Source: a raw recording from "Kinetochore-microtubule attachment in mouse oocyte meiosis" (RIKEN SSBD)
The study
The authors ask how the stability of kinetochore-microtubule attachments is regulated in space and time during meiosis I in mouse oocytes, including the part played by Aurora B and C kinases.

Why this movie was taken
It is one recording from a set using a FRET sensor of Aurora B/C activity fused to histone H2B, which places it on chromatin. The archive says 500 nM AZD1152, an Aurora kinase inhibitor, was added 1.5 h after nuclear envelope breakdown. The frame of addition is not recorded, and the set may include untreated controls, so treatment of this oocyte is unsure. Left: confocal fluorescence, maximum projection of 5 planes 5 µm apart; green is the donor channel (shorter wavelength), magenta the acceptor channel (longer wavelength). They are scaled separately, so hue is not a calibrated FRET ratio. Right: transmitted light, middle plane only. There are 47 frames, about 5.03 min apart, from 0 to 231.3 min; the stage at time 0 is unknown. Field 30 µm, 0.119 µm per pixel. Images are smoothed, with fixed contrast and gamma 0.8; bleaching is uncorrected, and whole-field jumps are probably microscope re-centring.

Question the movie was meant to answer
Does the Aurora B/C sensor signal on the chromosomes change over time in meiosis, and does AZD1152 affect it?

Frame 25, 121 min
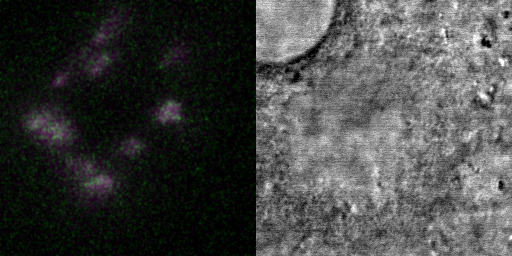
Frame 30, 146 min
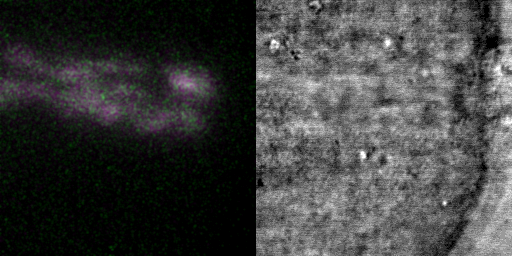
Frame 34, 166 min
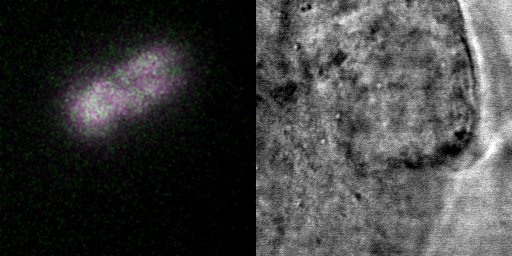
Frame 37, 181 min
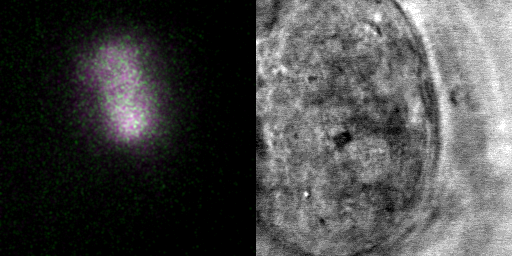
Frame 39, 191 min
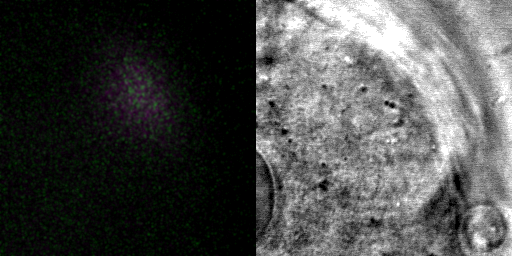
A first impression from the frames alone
Oocyte goes from open prometaphase ring to a division attempt without passing through a visible metaphase plate, then takes it back. Seen: an open ring up to about 126 min becomes a streaked band at 141-151 min. A furrow and lobe appear at 156-186 min, and one chromatin mass lies beside a smooth cortex by 226 min. No compact plate is seen before the stretch. Known: an intact checkpoint normally delays anaphase for hours, and strong Aurora inhibition is reported to bypass it and to cause polar-body retraction. Inference: the cell cycle and cortex went ahead while homologues had no stable attachments or stayed linked. This looks more informative about treatment than the small sensor change. It needs a second look because the whole sequence takes under 2 h and the treatment is unconfirmed.

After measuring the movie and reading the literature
Unaligned egg chromosomes precede a failed first division
In four of four mouse eggs the chromosomes were still scattered just before division began and ended in one joined body inside the egg, and in three of the four a clear bulge or polar body was taken back, much as already reported for eggs with Aurora B and C blocked, although no untreated egg was available to test the cause.

What could not be tested comes first: there is no clearly untreated oocyte, tubulin, securin or cyclin B, so the cause and the checkpoint claim remain inference.

An oocyte normally gathers its paired chromosomes on a plate, separates them and pinches off a polar body. Here chromosomes lie scattered around a clear area for 136 min. Their short axis is plate-like in 0 of 28 frames at three thresholds, while the same test flags 15-20 of 35 frames in sister movie L23, where a plate-like band is visible.

The first reader called the next step a stretch. From frame 27 to 31 it is mostly a narrowing: SD across the division axis falls from 4.70 to 1.90 um while SD along it goes from 6.96 to 7.28. Compared with frames 20-24, which the field edge cuts, it is about 20% longer, so some lengthening is possible. A cortical lobe forms, holds all the visible chromatin in frames 36-38, and is taken back.

Across the set, 4 of 4 oocytes begin from scattered chromosomes and 4 of 4 end with chromatin as one joined body in the egg. A clear lobe or polar body is taken back in 3 of 4; L22 shows only a brief furrow, and L16 flattens only in its last frame. Three of 4 are never plate-like; L23 is the exception. The three sister oocytes do lengthen.

The best explanation is ordinary for this experiment: with Aurora B and C blocked, chromosomes stay unaligned, the cell cycle goes on, and cytokinesis fails (about 0.8). PMC3937256 reports misalignment and extrusion followed by retraction when both kinases are disabled, and likens it to AZD1152 and ZM447439. Reviews list the same combination. Against a simple drug story, the donor/acceptor index falls only in L16 and is flat here.

Could the data processing have made this? Maximum projection of planes 5 um apart can hide a face-on plate and can merge separate chromatin, so 'no plate' and 'one mass' hold for the projection only. The lobe is seen in one transmitted plane. Gamma and late saturation limit intensity claims. They do not explain the scatter, the lobe or its retraction, and no frames repeat.

The source paper (Yoshida et al. 2015) could not be opened; the record gives the treatment, not this outcome. What might be new is a detail seen clearly in 1 of 4 oocytes. Interest is low.

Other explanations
(a) Division failure without effective drug (light damage, sensor overexpression, culture): about 0.12. For: no control. Against: a similar outcome in 4 of 4 and a match to the published inhibitor phenotype.
(b) A plate existed in main but lay face-on or between planes 5 um apart: about 0.1. For: a hollow ring can be a plate or belt seen end-on, and L23 changes from band to ring. Against: the later axis lies in the image plane and rows already lie along it at frames 27-28.
(c) Mitotic exit with spindle collapse rather than anaphase in main (a sub-reading of the best explanation): about 0.5. For: from frame 27 to 31 the length hardly changes while the width falls 2.5-fold. Against: about 20% longer than frames 20-24, and clear lengthening in L16, L22 and L23 (SD along axis about 4.3 to 9.0, 3.9 to 5.4, 4.0 to 7.2 um). Undecidable without tubulin or securin.
(d) A chromatin-bearing polar body left the field: below 0.05. Visible acceptor signal is not lost (2,084 at frame 34, 2,308 at 47), a weak test because of projection, gamma and saturation.

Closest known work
Nearest: PMC3937256 (opened, passages). Mouse oocytes with dominant-negative AURKC: misaligned univalents, polar body extruded then retracted, stated to resemble ZM447439 and AZD1152; 10 uM ZM447439 cited as bypassing the checkpoint. Same: misalignment, attempted extrusion, retraction. Differs: mainly a mutant, not drug 1.5 h after NEBD. Left over: only 5-min chromatin geometry during the failure.
PMC4534787 (opened, passages): review listing misalignment, premature segregation and cytokinesis failure with polyploid oocytes, partly recapitulated by high-dose ZM447439 and AZD1152.
PMC4542505 (opened, passages): review; loss of both kinases gives a non-functional checkpoint and retracted polar bodies.
PMC2903667, Yang et al. 2010: tried, not available.
PMC11461192 (opened, passages): a small fraction of AURKA/B double-knockout oocytes divides despite severe misalignment; differs because cytokinesis succeeds.
PMC5733479 and PMC7363986 (opened, passages): context only.

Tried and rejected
Field cutting as the cause of the constant length: frames 27 and 31 touch no edge, but frames 20-24 do, so the earlier baseline is unsure. Threshold choice: same direction at 0.7, 1 and 1.3 times Otsu. Dating the drug from donor/acceptor: main is flat (0.93 to 0.90), not possible. 'No plate' as a general feature: rejected because of L23. A retracted lobe in all four: narrowed to 3 of 4 after the L22 overlay. All chromatin in the lobe as a repeated feature: not supported by L22. Repeated frames: none. Homologue counting: not possible.

